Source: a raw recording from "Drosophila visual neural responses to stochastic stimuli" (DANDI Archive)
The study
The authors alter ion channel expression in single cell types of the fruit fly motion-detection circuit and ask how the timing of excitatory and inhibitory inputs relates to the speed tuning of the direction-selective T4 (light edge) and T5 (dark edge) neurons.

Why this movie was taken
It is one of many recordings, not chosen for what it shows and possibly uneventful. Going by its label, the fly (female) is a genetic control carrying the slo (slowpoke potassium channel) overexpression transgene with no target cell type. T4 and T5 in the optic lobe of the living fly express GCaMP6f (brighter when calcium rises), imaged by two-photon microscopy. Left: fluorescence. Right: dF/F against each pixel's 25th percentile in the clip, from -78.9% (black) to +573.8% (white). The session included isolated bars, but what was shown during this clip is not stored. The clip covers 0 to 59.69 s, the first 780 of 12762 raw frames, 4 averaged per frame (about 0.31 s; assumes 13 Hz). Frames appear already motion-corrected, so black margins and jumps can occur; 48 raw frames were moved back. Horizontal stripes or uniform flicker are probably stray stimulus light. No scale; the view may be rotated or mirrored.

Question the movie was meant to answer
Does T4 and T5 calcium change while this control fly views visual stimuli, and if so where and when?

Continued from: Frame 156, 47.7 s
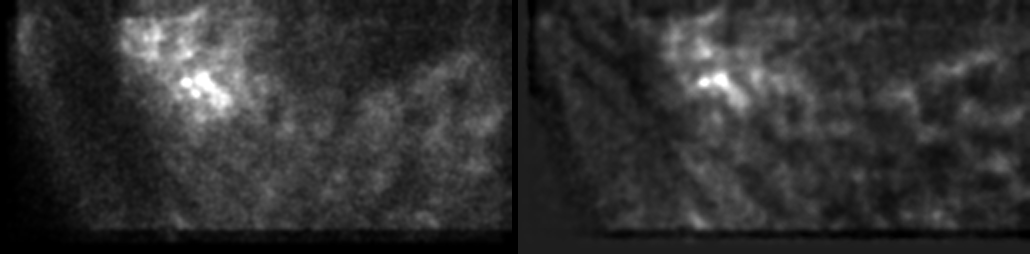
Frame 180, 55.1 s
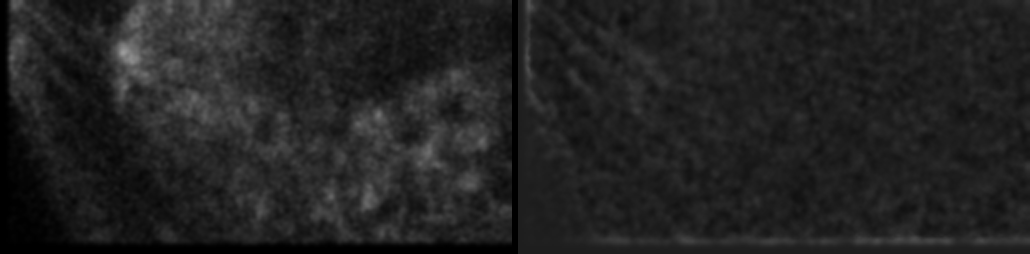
T4/T5 calcium completes the sweep in the strip and then clears, probably because the edge leaves the last receptive fields on this path. At 48.0 s the strip is about two and a half times its baseline brightness while the patch beside it fades. The strip is down to about 50% above baseline at 48.9 s and near rest by 50 s, and the patch at the upper border fades more slowly over the same seconds. This timing fits calcium extrusion plus GCaMP6f decay. The strip rise is too large, and fades too smoothly, to be resting signal brought into view by a depth change, so activity did reach the strip.

From about 49 to 52 s the neuropil and cluster stay weakly raised, by 20-50%, with thin processes visible near the lower margin, so a little activity or slow clearance outlasts the sweep. The cluster's bright outlines vanish as its patches sharpen, pointing to displacement, and the faint oblique streaks after 53.8 s probably have the same cause. Calcium is then close to baseline everywhere. Large sweeps peaked near 12, 25, 35 and 47 s, so this quiet resembles a gap between repeated stimuli, though the stimulus is unknown.

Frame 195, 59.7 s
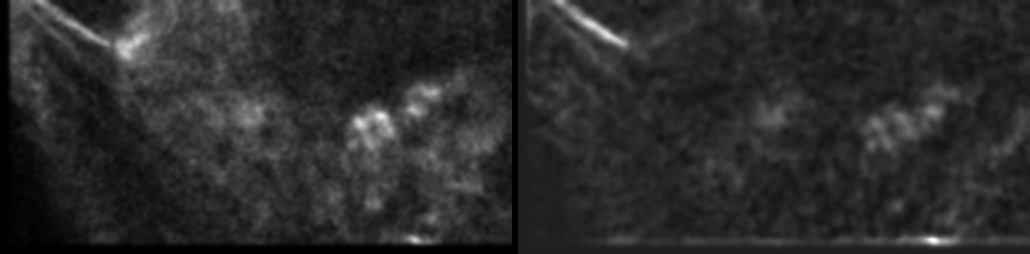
T4/T5 calcium stays at baseline until about 57.5 s, then a fifth response episode begins, probably as another effective edge arrives. Small arcs on the cluster's far side rise weakly from 57.8 s. The oblique neurite entering the strip begins to rise at 58.2 s and has doubled by 58.5 s, slightly ahead of most of the far-side row. By 59.1 s an oblique row of paired spots along the cluster's inner edge is bright around dark gaps, probably T4/T5 neurites or arbors in neighbouring columns. The row is fading in place by 59.7 s, consistent with calcium clearance and GCaMP6f decay, as a diffuse patch continues to rise in the neuropil between cluster and strip.

The neurite keeps rising to about two and a half times its baseline. It is sharper and stronger than the displacement streaks seen during the quiet, and nearby tissue holds position, favouring calcium entry. Row and neurite rising together match the start of the first episode at 9.2-11.4 s, before its sweep set off from the strip, so the same stimulus may have returned. The clip ends before any sweep, and direction tuning cannot be judged without the stimulus record.

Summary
T4 and T5 dendrites combine offset excitatory and inhibitory inputs, so a moving edge depolarizes them, calcium enters and GCaMP6f brightens. In this control fly, calcium lay near baseline between four large sweeps, apart from small events, and a fifth episode was just starting at the end.

Each sweep crossed the neuropil between strip and far-side cluster in about 2-3 s. At 11.4-13.5 s and 23.7-25.8 s it ran from strip to cluster; at 33.2-35.7 s and 45.5-48.0 s from cluster to strip. The strip, more than doubling at most, was the first or last station each time. The outer layer joined only the first and third sweeps, rising three- to sixfold and reversing its own order with the neuropil; it stayed near baseline in the second and fourth. At 9.2-11 s and from 58.2 s an oblique neurite and a far-side row rose together, without a sweep between them. Most sites dropped sharply within about a second, consistent with calcium clearance and GCaMP6f decay.

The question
Yes, T4/T5 calcium changes strongly, locally and repeatedly, so the movie answers where and when. Sites lit in order across the tissue, some saturating dF/F, while neighbours held position. At 55-57 s the same tissue was at baseline.

A visual cause is well supported. Four other control flies of this dataset show their large episodes within about 1.5 s of these times, and their four sweeps run in the same out, out, in, in order. Such shared timing fits a common stimulus sequence, not spontaneous activity or movement. The stimulus record is still missing, so the movie cannot give direction or speed tuning, separate T4 from T5, or show any effect of slowpoke.

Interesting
1. The outer layer responded in alternate sweeps, here and in the three other control flies with a similar layer measured. T4 responds to brightening and T5 to darkening edges (PMC5582866), so it may hold dendrites of one type and edge polarity may alternate. The pattern is clear, its cause a guess. T4-only and T5-only drivers with the stimulus log would decide.

2. Near the cluster, outward and inward sweeps took parallel strata: the first two ran farther from the inner edge, the last two along it. Opposite preferred directions end in separate lobula plate layers (PMC5582866), so these may be two such layers. I am moderately confident, because displacement shifts the tissue slightly. Opposite motion of one polarity, imaged with a calcium-independent red marker, would test this.

3. Oblique neurites brightened near 11, 24, 35 and 59 s. Calcium may enter the connecting fibres during signalling, not only the arbors. I am fairly confident for 11 and 59 s, when the tissue was steady. Sparse labelling and imaging at several depths would show whose fibres these are.

